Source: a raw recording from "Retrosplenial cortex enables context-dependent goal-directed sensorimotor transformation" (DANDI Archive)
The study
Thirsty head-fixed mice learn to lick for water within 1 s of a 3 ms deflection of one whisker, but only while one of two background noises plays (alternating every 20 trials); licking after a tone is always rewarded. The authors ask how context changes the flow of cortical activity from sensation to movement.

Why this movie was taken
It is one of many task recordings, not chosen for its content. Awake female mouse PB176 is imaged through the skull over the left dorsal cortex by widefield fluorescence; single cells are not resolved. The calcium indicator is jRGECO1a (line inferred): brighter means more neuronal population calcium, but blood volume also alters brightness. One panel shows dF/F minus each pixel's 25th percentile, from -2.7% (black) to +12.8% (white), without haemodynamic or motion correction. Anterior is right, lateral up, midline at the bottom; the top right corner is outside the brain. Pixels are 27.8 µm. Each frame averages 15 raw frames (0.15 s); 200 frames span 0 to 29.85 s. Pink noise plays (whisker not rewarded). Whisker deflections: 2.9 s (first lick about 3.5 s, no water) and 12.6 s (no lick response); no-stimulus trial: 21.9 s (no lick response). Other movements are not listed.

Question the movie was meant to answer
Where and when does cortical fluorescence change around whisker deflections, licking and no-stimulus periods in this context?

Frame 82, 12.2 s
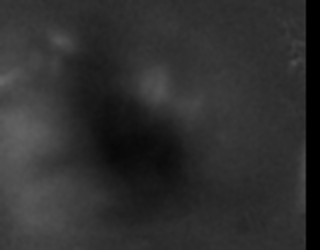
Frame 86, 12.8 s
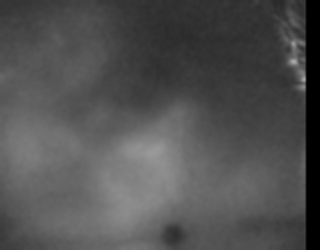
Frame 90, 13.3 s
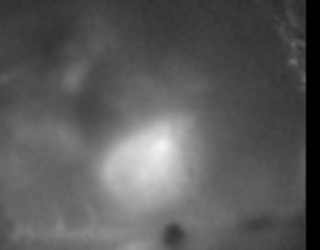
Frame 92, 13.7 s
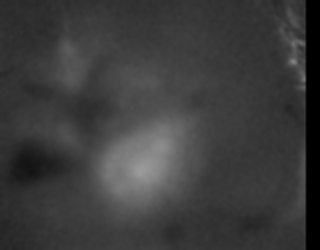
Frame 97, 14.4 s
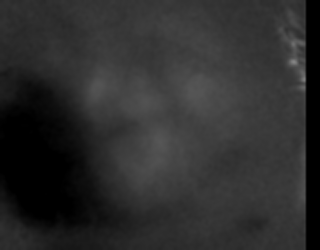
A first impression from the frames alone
Posterior cortex flips between bright and display floor within one or two 0.15 s steps, repeatedly and without a listed stimulus. Seen: the notes record swings of up to about 6 percentage points at 9.9-10.2 s and 24.8-25.1 s. The sheets show whole-territory troughs at 14.4, 22.1, 23.9 and 25.5 s. Established: bouts near 5 Hz occur in visual cortex of awake mice (PMC12894671, cited in the notes), and local haemodynamic changes are normally slower than these steps. Inference: these may be oscillation bouts blurred by 0.15 s averaging, off periods, or changes in retinal input from blinks, saccades or ambient light. The background explains none of them. The troughs look as striking as the rises, so synchronised pausing may be the main event.

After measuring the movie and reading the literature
Rapid posterior cortex flicker, probably a known rhythm
In this mouse the probable visual cortex and a strip near the midline darken and brighten together within about a sixth of a second (9 of 9 flips), which resembles brief rhythmic bouts already described in these areas, although the movie is too slow to show that it is the same rhythm.

Tests that could settle the cause cannot be run here: there are no unaveraged frames, eye video, reflectance or electrodes. What follows is a confirmed pattern with an inferred identity.

The pattern is real. The posterior box makes nine flips of more than 2 points in 30 s; the largest fall 5.6-5.8 points in one 0.15 s frame and recover by over 5 in the next. They reach the display floor, so their depth is underestimated. A rounded posterior patch, probably visual cortex, moves with a strip near the midline, probably retrosplenial: same direction in nine of nine flips, more than half as strongly in seven. Barrel, motor and anterior regions usually share the direction, but never reach half the size. That speaks against a lamp or frame error, and fine image texture does not change more at flips, which speaks against movement. 

Some parts of the first description do not hold. The troughs at 14.4, 22.1 and 25.5 s end slower declines. Dips do not outweigh peaks in this clip, although clipping weakens that test and dips do outweigh peaks in the same mouse's other session. 

The flips are bunched in time more than surrogates with the same spectrum and amplitudes, but no more numerous, so periodicity is not shown. Averaging 15 raw frames keeps only half of a 4 Hz wave and under a third of a 5 Hz one, and can turn a faster rhythm into this alternation. I also tested whether flips occur when motor cortex is quiet. They do in two other clips, but not significantly in this one, so I drop it as a general claim. 

Clear repeats appear in two of four other calcium movies, covering two of four calcium mice. The other two show one flip each. The single calcium-insensitive control shows none, with a largest step of 1.2 points. Fast flips are not exclusive to posterior cortex: barrel cortex shows four here and twelve in the same mouse's other clip.

The source passages I read do not describe these events. The nearest published result I opened is voltage imaging across awake mouse cortex, with spontaneous 5-Hz bouts in visual and retrosplenial cortex and none notable in barrel or motor areas. Task-related 3-6 Hz calcium power has also been reported, though more globally. What remains new is only a similar footprint in a calcium recording during a whisker task.

I judge a blurred view of those bouts about 52% likely, local pauses 20%, and changes in visual input 18%. Interest is low because the areas and bout character are in print.

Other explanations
1. Isolated pauses (off-periods), alone or mixed in: about 20%. For: single dips (frames 97, 116); dips outnumber peaks and skew is positive in PB176's other clip; clipping hides depth. Against: symmetric steps in the main clip. Needs electrodes.
2. Retinal input changes (blinks, saccades, ambient light): about 18%. For: visual territory; no eye data. Against: the strip moves nearly as much, and dips recur within 0.6 s (weak). Not excluded.
3. Blood, motion, illumination or frame errors: about 7%. Against: motor, barrel and anterior boxes exceed half size in 0 of 9 flips; fine-texture change at flips 0.069 against 0.067 elsewhere; control steps at most 1.2. For: fine-texture change is slightly raised at flips in PB175 (0.085 against 0.067), edge flicker at troughs is raised in PB176's other clip (0.19 against a median of 0.14) and PB175 (0.25 against 0.18), and only one control clip from another mouse was opened.
4. Epileptiform discharge: about 3%, judged from absence of outsized spikes only; no electrical test.

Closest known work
PMC12894671 (opened): cortex-wide voltage imaging, awake head-fixed mice; spontaneous 5-Hz bouts in V1 (median 0.025/s, 540 ms) and in RSC; co-occurrence described mainly for evoked bouts, with a spontaneous distribution in Fig. 5c; none notable in barrel or motor cortex. Same: areas, wakefulness, spontaneity, bouts. Differs: voltage, haemodynamics corrected, frequency resolved, no task. Left as new: only that a calcium indicator in a whisker task shows flips with a similar footprint.
PMC7758730 (opened): widefield calcium in task mice; 3-6 Hz power relates to disengagement. Differs: mainly global, largest effect in somatomotor cortex, power rather than events.
PMC6181368 (opened): indicator half-decay only.
PMC8018737 and PMC12632314: abstracts only (familiarity 5-Hz in V1; optogenetically induced ON/OFF periods).
PMC5444194, PMC8815448: tried, not in the open collection; known here only as cited by PMC12894671.

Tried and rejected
Motor quiescence as the setting: dropped as a general claim after a circular-shift test failed in the main clip; the earlier trough percentiles were biased, because visual and motor traces correlate 0.65. Periodicity: not supported by flip counts in PB176. 'Troughs are the main event': not supported in the main clip, but favoured in the same mouse's other clip. Frame loss or lamp flicker: rejected, anterior field barely changes. Motion: no rise in fine texture or edge flicker (0.19 against a median of 0.18) in the main clip.
Processing: 15-frame averaging and the 6.7 Hz rate can alias a faster rhythm into alternation and set its apparent rate and size; percentile subtraction shifts the offset but cannot make a single-frame dip; display clipping shortens dips; the clip was not chosen for content. None would confine the change to two posterior patches.
V1-strip delay: not testable at 0.15 s (published lag about 18 ms).

